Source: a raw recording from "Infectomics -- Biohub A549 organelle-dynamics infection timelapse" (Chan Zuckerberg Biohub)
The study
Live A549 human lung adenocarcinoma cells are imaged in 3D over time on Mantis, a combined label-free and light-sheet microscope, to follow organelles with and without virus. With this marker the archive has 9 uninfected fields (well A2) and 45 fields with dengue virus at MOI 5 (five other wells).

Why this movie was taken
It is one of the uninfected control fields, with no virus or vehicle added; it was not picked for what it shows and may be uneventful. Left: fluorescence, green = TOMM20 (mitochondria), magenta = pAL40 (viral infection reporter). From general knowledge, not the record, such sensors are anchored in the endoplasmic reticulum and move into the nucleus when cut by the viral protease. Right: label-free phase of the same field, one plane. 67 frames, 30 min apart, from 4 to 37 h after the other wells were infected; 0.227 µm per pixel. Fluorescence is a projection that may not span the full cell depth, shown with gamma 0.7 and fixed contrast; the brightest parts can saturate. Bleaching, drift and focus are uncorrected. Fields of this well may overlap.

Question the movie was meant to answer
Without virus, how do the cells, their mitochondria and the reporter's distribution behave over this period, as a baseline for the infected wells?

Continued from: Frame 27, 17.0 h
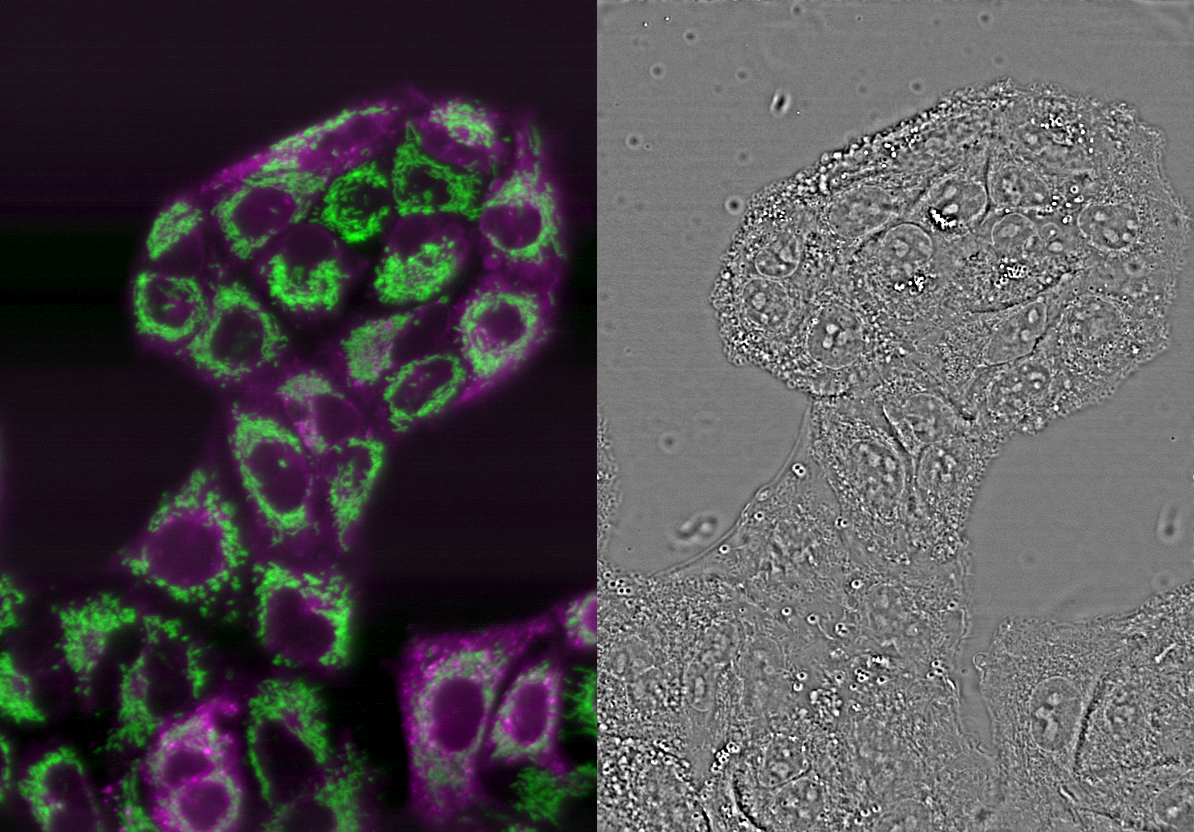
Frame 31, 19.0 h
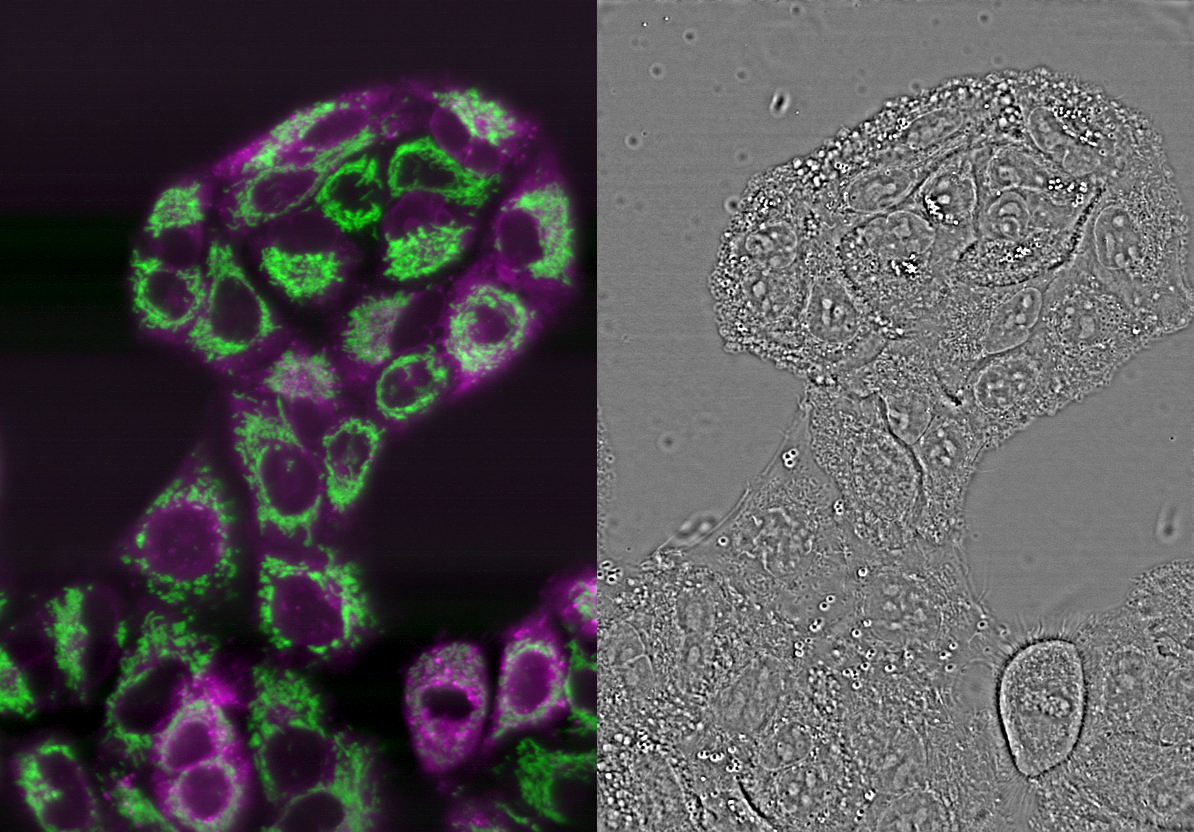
After a pause in new rounding, the lower-right cell apparently enters mitosis. Its margin first meets the lower island's at about 17.5 h, joining the right-hand cells to the sheet. It is still flat at 18.5 h, but by 19 h it has contracted into a sharply outlined egg shape, leaving fine retraction fibres around its former footprint. TOMM20-labelled mitochondria and reporter-rich membranes fill the rounded cytoplasm around a smaller, darker centre, probably where condensed chromosomes and the forming spindle exclude organelles. No division is visible yet. The empty centre says little about cleavage, because once the nuclear envelope opens in mitosis a freed sensor would also spread through the cell; the interphase nucleus just before, at about half the perinuclear level, is the better evidence that the sensor is uncut.

In the upper island, mitochondria keep becoming polarised without division. The upper right-edge daughter shifts its collar into an outer cap by 18 h and holds it, while the left central cell's crescent contracts into a lateral clump. Borders around these central cells sharpen, so crowding probably helps push mitochondria to one side, although microtubule-organising centre position could also matter.

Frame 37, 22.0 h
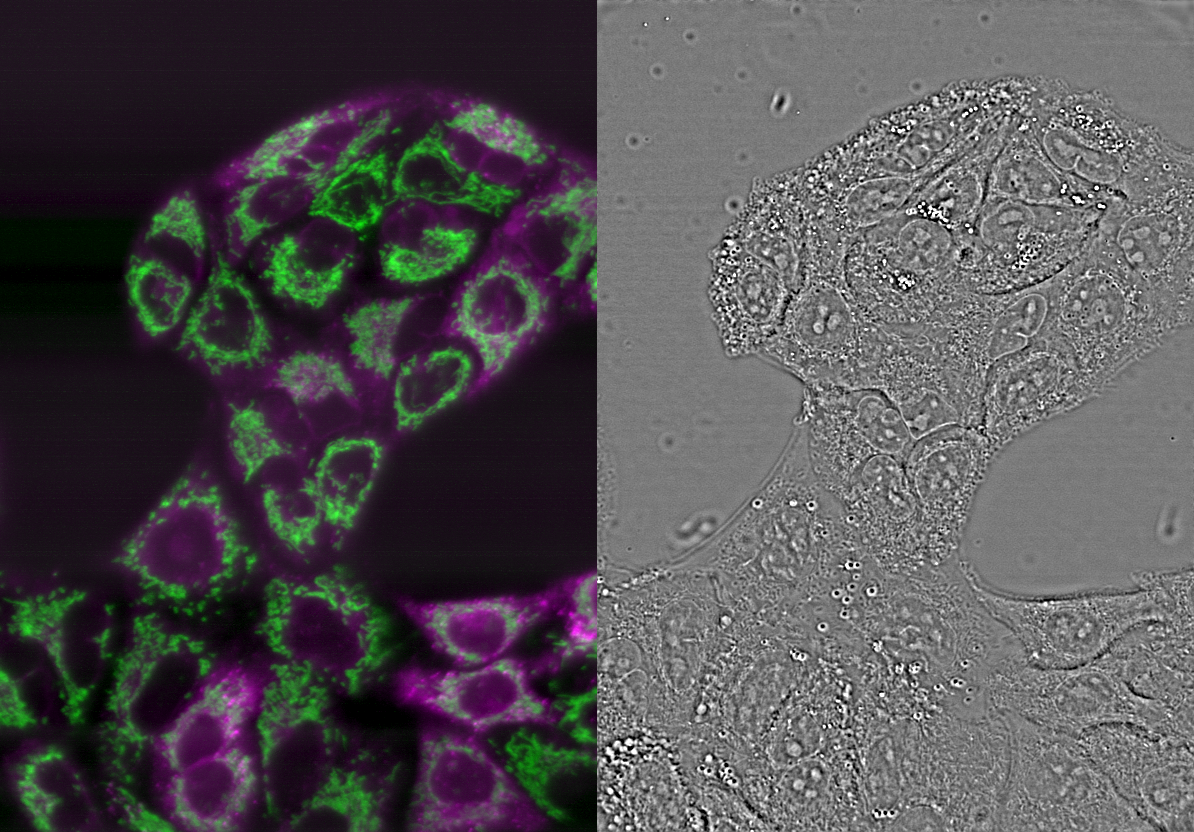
Two mitoses finish and both daughter pairs rejoin the epithelium, so the control cells are still proliferating. The lower-right cell divides along its long axis by 19.5 h. Its reporter-rich daughters are respreading by 20 h, and a neighbour slips between them, an active rearrangement that separates sisters. The left neck cell, flat at 19 h, is a sphere with a mitochondria-poor centre at 19.5 h and two daughters at 20 h. As these flatten, their mitochondria shift from collars into a lateral patch and a cup, showing again that polarised clusters can form soon after uninfected division.

In the upper lower-right daughter a bright reporter patch, probably Golgi or ER, overlaps one side of the nucleus at 22 h; the rest of the nucleus stays at about two thirds of the cytoplasm. The large left daughter of the earlier bridging cell is different: from about 20 h reporter over its nucleus roughly equals its weak cytoplasmic signal. Overlying ER is likely, but a minor soluble pool cannot be excluded, so a reporter-poor nucleus is not a universal baseline here.

The upper island's right margin spreads out of the field, while the left central clump opens partly around its nucleus, probably as crowding eases.

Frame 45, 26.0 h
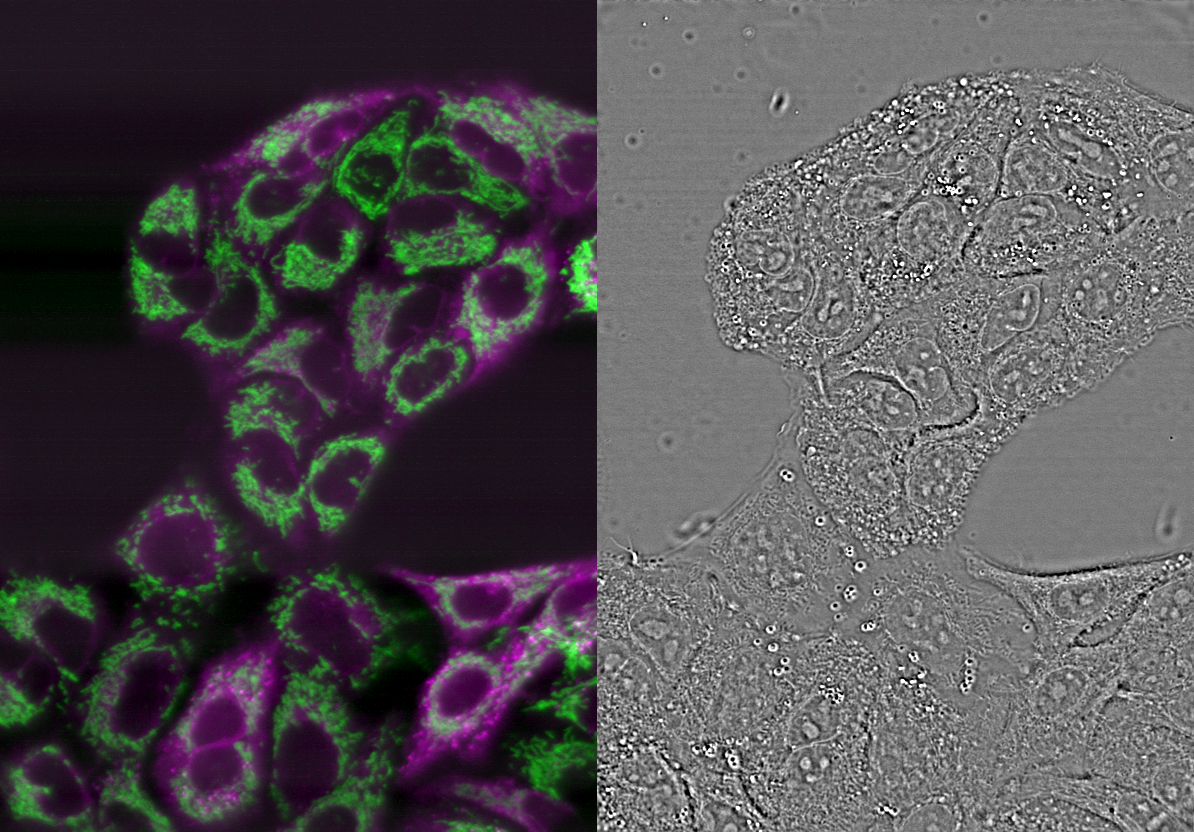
The A549 cells mostly spend this interval in interphase, shifting position and repacking mitochondria; I see no division completed in view. At the upper island's right edge, a compact, TOMM20-bright cell enters view by 25.5 h, but too little shows to tell mitosis from crowding.

The upper lower-right daughter's reporter patch clears from over its nucleus by 22.5 h, and the nuclear level falls from about two thirds of the cytoplasm at 22 h to half by 24 h and 0.4 at 26 h as the cell elongates. That argues against accumulating cleaved sensor and fits ER thinning over the nucleus as the cell flattens. The large left bridging daughter keeps roughly equal nuclear and cytoplasmic signal until about 24.5 h, then its nucleus dips below its cytoplasm by 26 h; a temporary, weak match of this kind can occur without virus.

In the leftmost pair, the lower daughter's collar becomes an outer cap by about 24 h, and its neighbour's collar opens into a crescent by 26 h. A neck cell's broad patch narrows into a tapered wedge beside a sharpening border, probably deformed by neighbours. The adjacent neck ring persists throughout, so mitochondrial layout can be stable for hours or shift without division.

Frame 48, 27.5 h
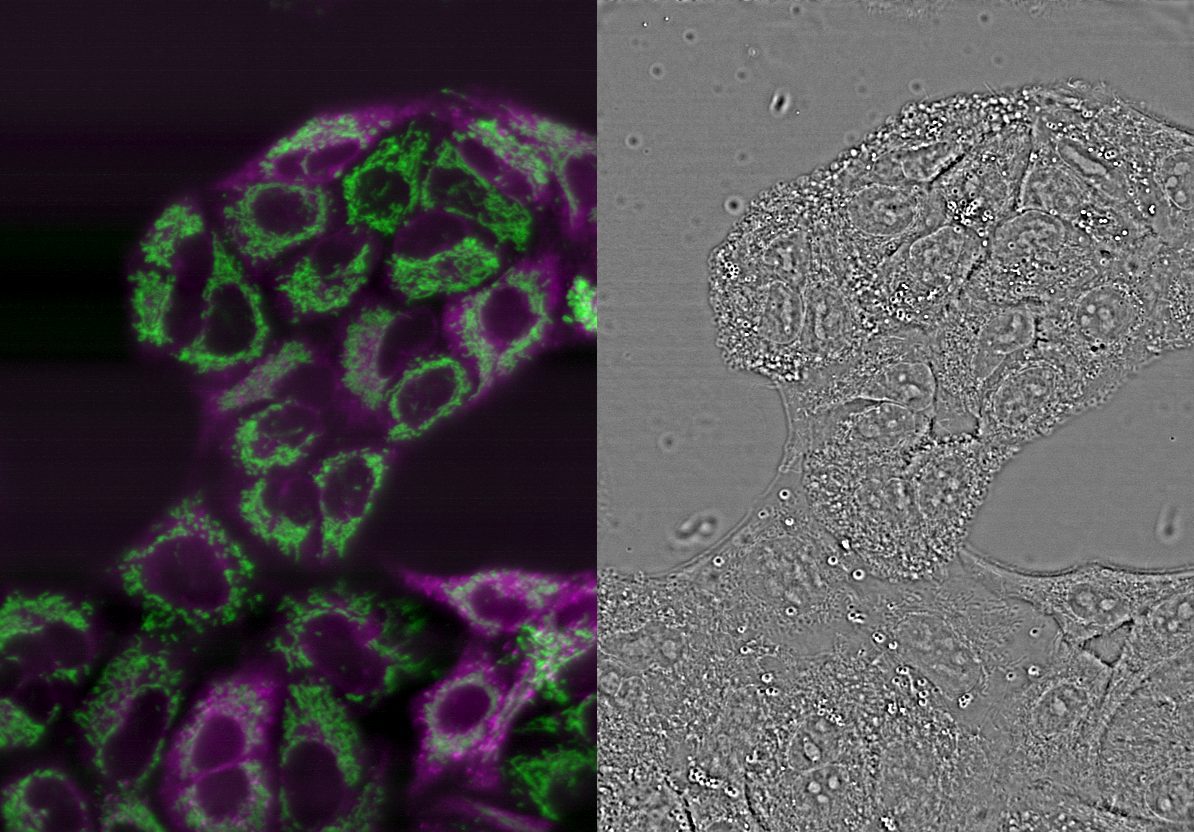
The A549 cells stay in interphase, and the main activity is neighbours shifting against each other and repacking their mitochondria; I see no mitotic rounding in full view. In the neck cell above the lowest pair, a lateral TOMM20 patch sends strands across by 26.5 h and becomes a cup around most of the nucleus by 27.5 h. Its wedge-shaped neighbour pulls in its mitochondrial tail by 27 h, then stretches into an oblique band. The sharp border between them softens meanwhile, consistent with local crowding easing and mitochondria following cell shape.

Near the left margin, one crescent opens into an almost closed frame, and a cell above widens its collar into a ring. Small gaps open where neck cells meet and between reporter-rich cells in the lower island, probably as junctions are pulled apart during rearrangement.

The reporter stays lower over nuclei than in cytoplasm in the clearly resolved reporter-rich cells. The bright right-edge cell remains too cropped to classify.

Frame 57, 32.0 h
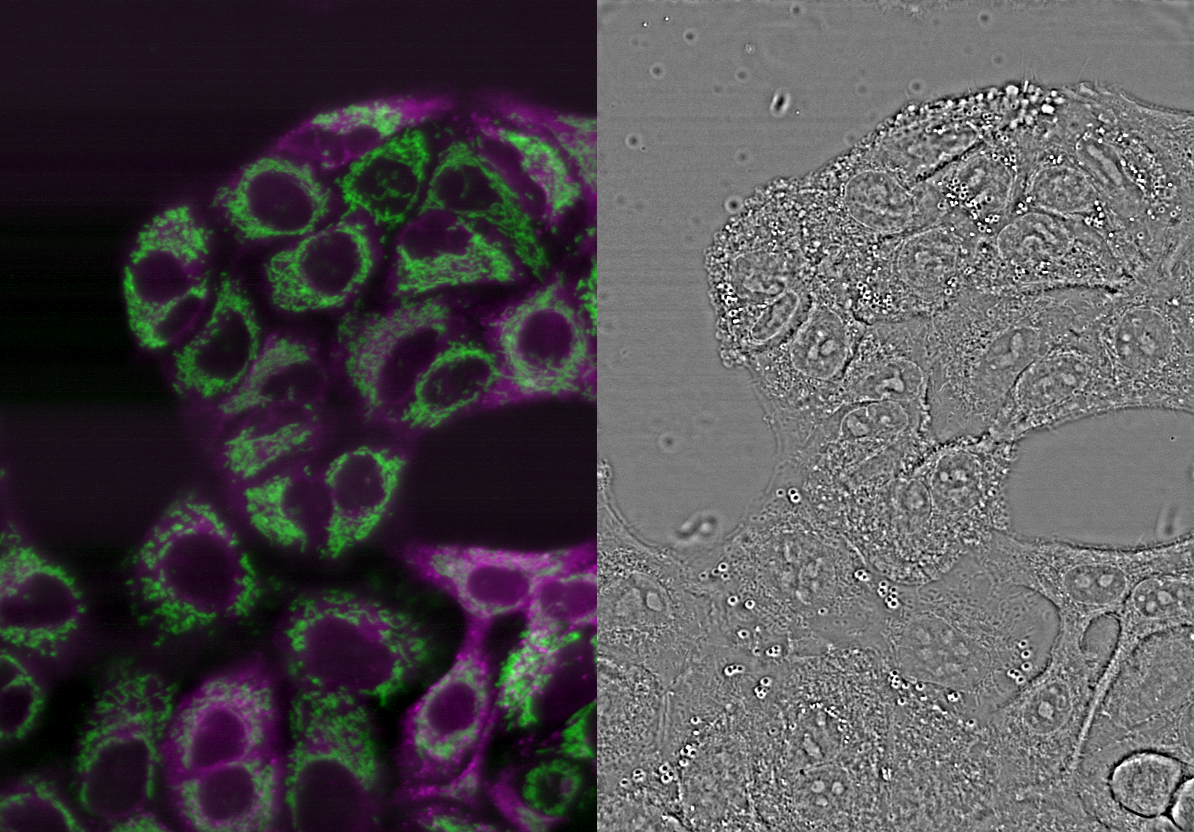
The A549 cells are still dividing late in the control series. At the lower-right edge, a TOMM20-labelled cell that is flat at 31 h rounds into one large sphere, partly cut off by the field edge, at 31.5 h. By 32 h two smaller rounded outlines touch there, and the one in view has mitochondria ringing a darker centre, so these are most likely new daughters.

The epithelium is also spreading and deforming. The upper island's right margin advances into the open space, whose visible area shrinks by more than a third between 28 and 32 h, while the gap between reporter-rich cells in the lower island widens. The cell beside that gap narrows into a spindle joined to its upper neighbour by a thin bridge, probably stretched by opposing traction. Its nucleus stays reporter-poor. The large left bridging daughter's nucleus is now clearly dimmer than its cytoplasm, from about 30 h, so its earlier near-equal signal did not last.

Mitochondria repack without division: the left central cell's crescent closes into a ring by about 30 h. The neck cell's cup collapses back to a patch by 28 h, and the cell below condenses its cup into a lateral clump by 29 h and holds it for about three hours.

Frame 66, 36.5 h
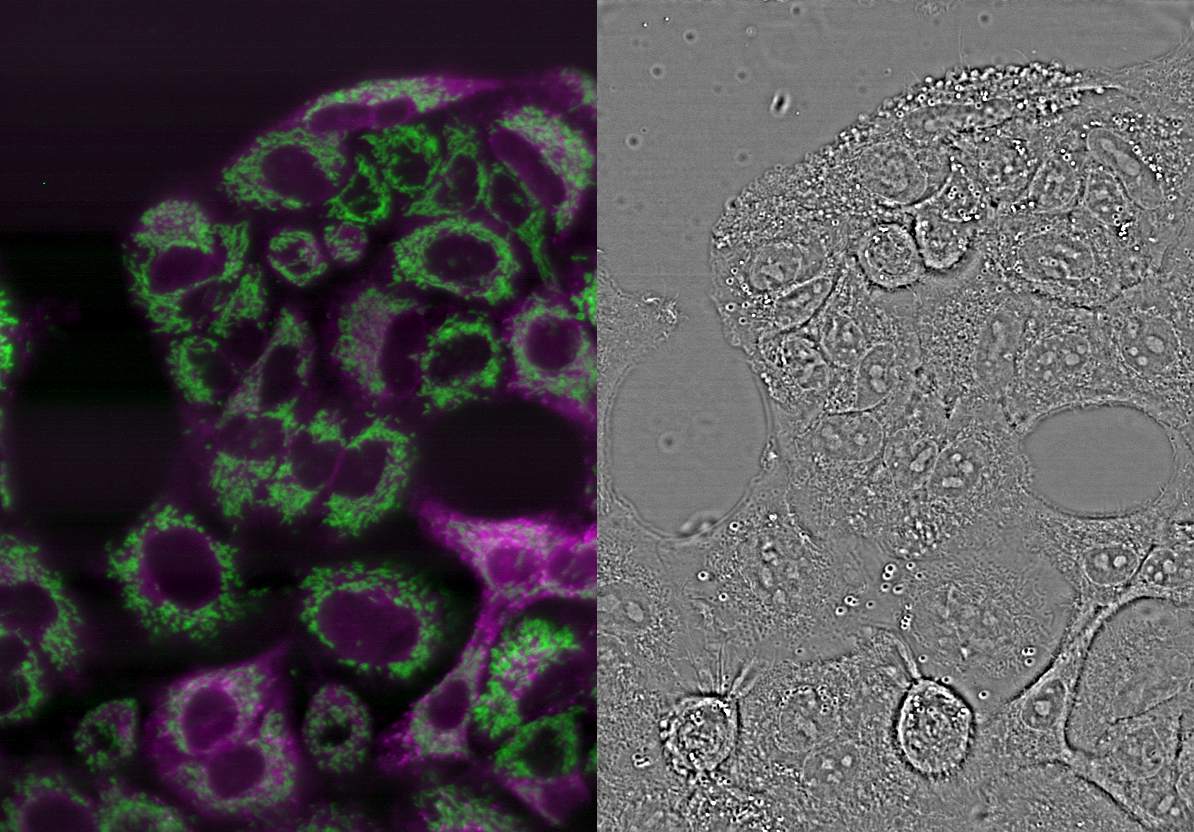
The A549 cells enter a late burst of division, and some are second divisions within this movie. In the upper island, four cells round in succession at 33, 34, 35 and 35.5 h. Each resolves into two daughters within 0.5–1 h, and the last pair is still round at 36.5 h with separate TOMM20-labelled groups. The second is a daughter from the 6 h division and the fourth a daughter from the 4.5 h division, so their cycles last about 28.5 and 32 h. The other two are the TOMM20-bright cells, which had not divided since 4 h. The lower-right pair flattens by 33 h, supporting recent division.

Two lower-island cells, the sisters born at 5 h, have also rounded on retraction fibres, at 35 and 36 h. Both have a mitochondria-poor centre, drawn out as a dark bar at 35.5 h in the first, as expected where aligned chromosomes exclude organelles. That first cell is still round and now blebby at 36.5 h without clear daughters, so a slow mitosis is more likely than death.

Spreading cells fully enclose the space to the right of the neck by 36 h, while the space to the left still opens through a channel. The neck clump reopens into a cup by 33 h. The reporter shows no new nuclear accumulation through these divisions.

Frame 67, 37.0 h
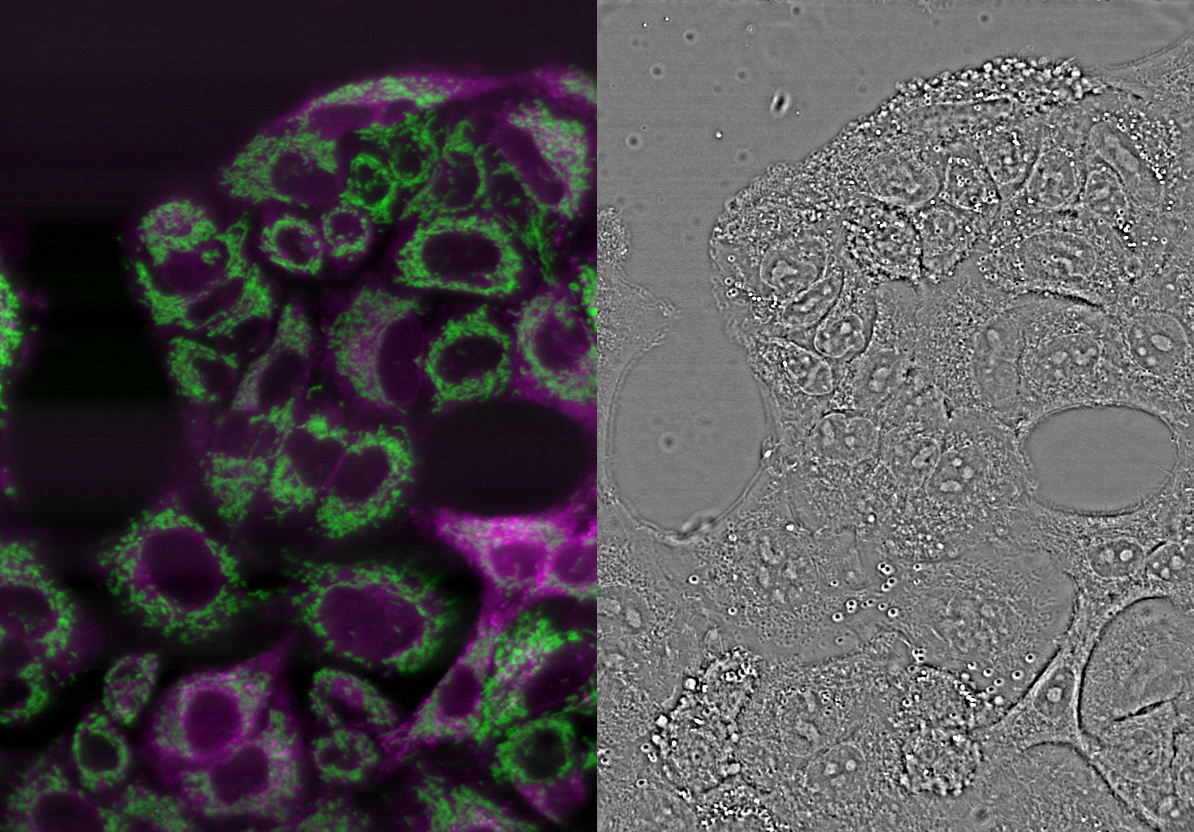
The late burst of division continues, and both rounded lower-island cells resolve into daughters. The one that rounded later is now two small cells, each with its own TOMM20-labelled share. The round, blebby cell that rounded first has also become two cells with separate mitochondrial groups, so it was in mitosis, probably a slow one of about 2 h, rather than dying. As these two are sisters born at 5 h, both took about 32 h from one division to the next, even though the second spent less time round. Their sharp phase outlines have given way to blebbing, granular borders, as expected while cortical tension relaxes and adhesion returns.

The last upper pair is respreading, and TOMM20 collars already surround both reporter-poor nuclei. In one new lower daughter, a reporter patch sits beside the dark nuclear area, probably ER or Golgi rather than cleaved sensor.

The large bridging daughters born around 8 h have not divided again, but 29 h is still within the range of the cycles seen here.

As a baseline, then, uninfected cells keep dividing and can cluster their mitochondria reversibly, with no sustained nuclear accumulation of reporter.

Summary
These A549 cells form a living epithelial sheet in which division, spreading and crowding keep reshaping the mitochondria. About a dozen cells divide between 4.5 and 20 h. I saw no completed division in view from then until about 32 h, and a second burst of seven runs from 32 to 37 h. Each mitotic cell rounds, often on retraction fibres, and disperses its mitochondria, in some cells around an organelle-poor centre. Most then produce two daughters within about an hour, which respread over the next one or two hours. One cell that became blebby took about 2 h. Both daughters inherit TOMM20-labelled mitochondria. Four cells could be followed from one division to the next, over about 28.5, 32, 32 and 32 h.

Between divisions, mitochondria shift among perinuclear rings, crescents and one-sided clumps, probably following cell shape and crowding. The upper and lower islands are joined by a neck throughout; the separate right-hand cells meet the lower island at about 17.5 h, and advancing margins leave an enclosed oval opening to the right of the neck from 36 h. The reporter stays mainly cytoplasmic, probably on ER, and its level varies widely between neighbours.

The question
The movie answers partly. It shows clearly that uninfected cells stay proliferative and well spread, with no clear death. Mitochondria can cluster to one side and reopen without virus (compare 9.5, 17 and 27.5 h), so clustering alone should not be scored as infection. For the reporter, most resolvable nuclei stay at roughly 0.4–0.8 of their perinuclear cytoplasm, including at 37 h. The main exception is the large left daughter of the bridging cell, whose nuclear signal about equalled its weak cytoplasm from 20 to 24.5 h and fell to about 0.6 by 30.5 h. Other dengue protease sensors enter the nucleus when cut (PMC5697845), and in one infected field of this experiment the bright nuclei I measured from 13.5 h on were about five or more times brighter than their cytoplasm. Near-equal signal is therefore within the control range. Projection, saturation and bleaching still prevent a firm nuclear threshold from this one field.

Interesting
1. Divisions pause from about 20 to 32 h. Partial synchrony is one explanation, but the early divisions are spread over 16 h, and two other control fields of the well contain rounded, probably mitotic cells between 20.5 and 29.5 h, so the lull may be chance in a small field. The large neck cells born around 8 h had only 29 h to return, so their not dividing is no exception. Confidence is high for the lull here and low that it is general. Lineage tracking across the nine control fields, with a FUCCI reporter, would test it.

2. One-sided mitochondrial clumps often accompany sharp borders between crowded cells and sometimes reopen as borders soften. Crowding or centrosome position could drive this. Confidence is high that clumps reverse, low on mechanism. Measuring cell height in the 3D data, labelling centrosomes, and confining cells on micropatterns would separate the two.

3. Openings in the sheet acquire smooth, curved edges, especially beside the neck at 27.5 and 37 h. A shared actomyosin cable may hold these edges under tension. Confidence is low, since actin is unlabelled. Imaging actin and myosin, then cutting the edge with a laser, would test it.

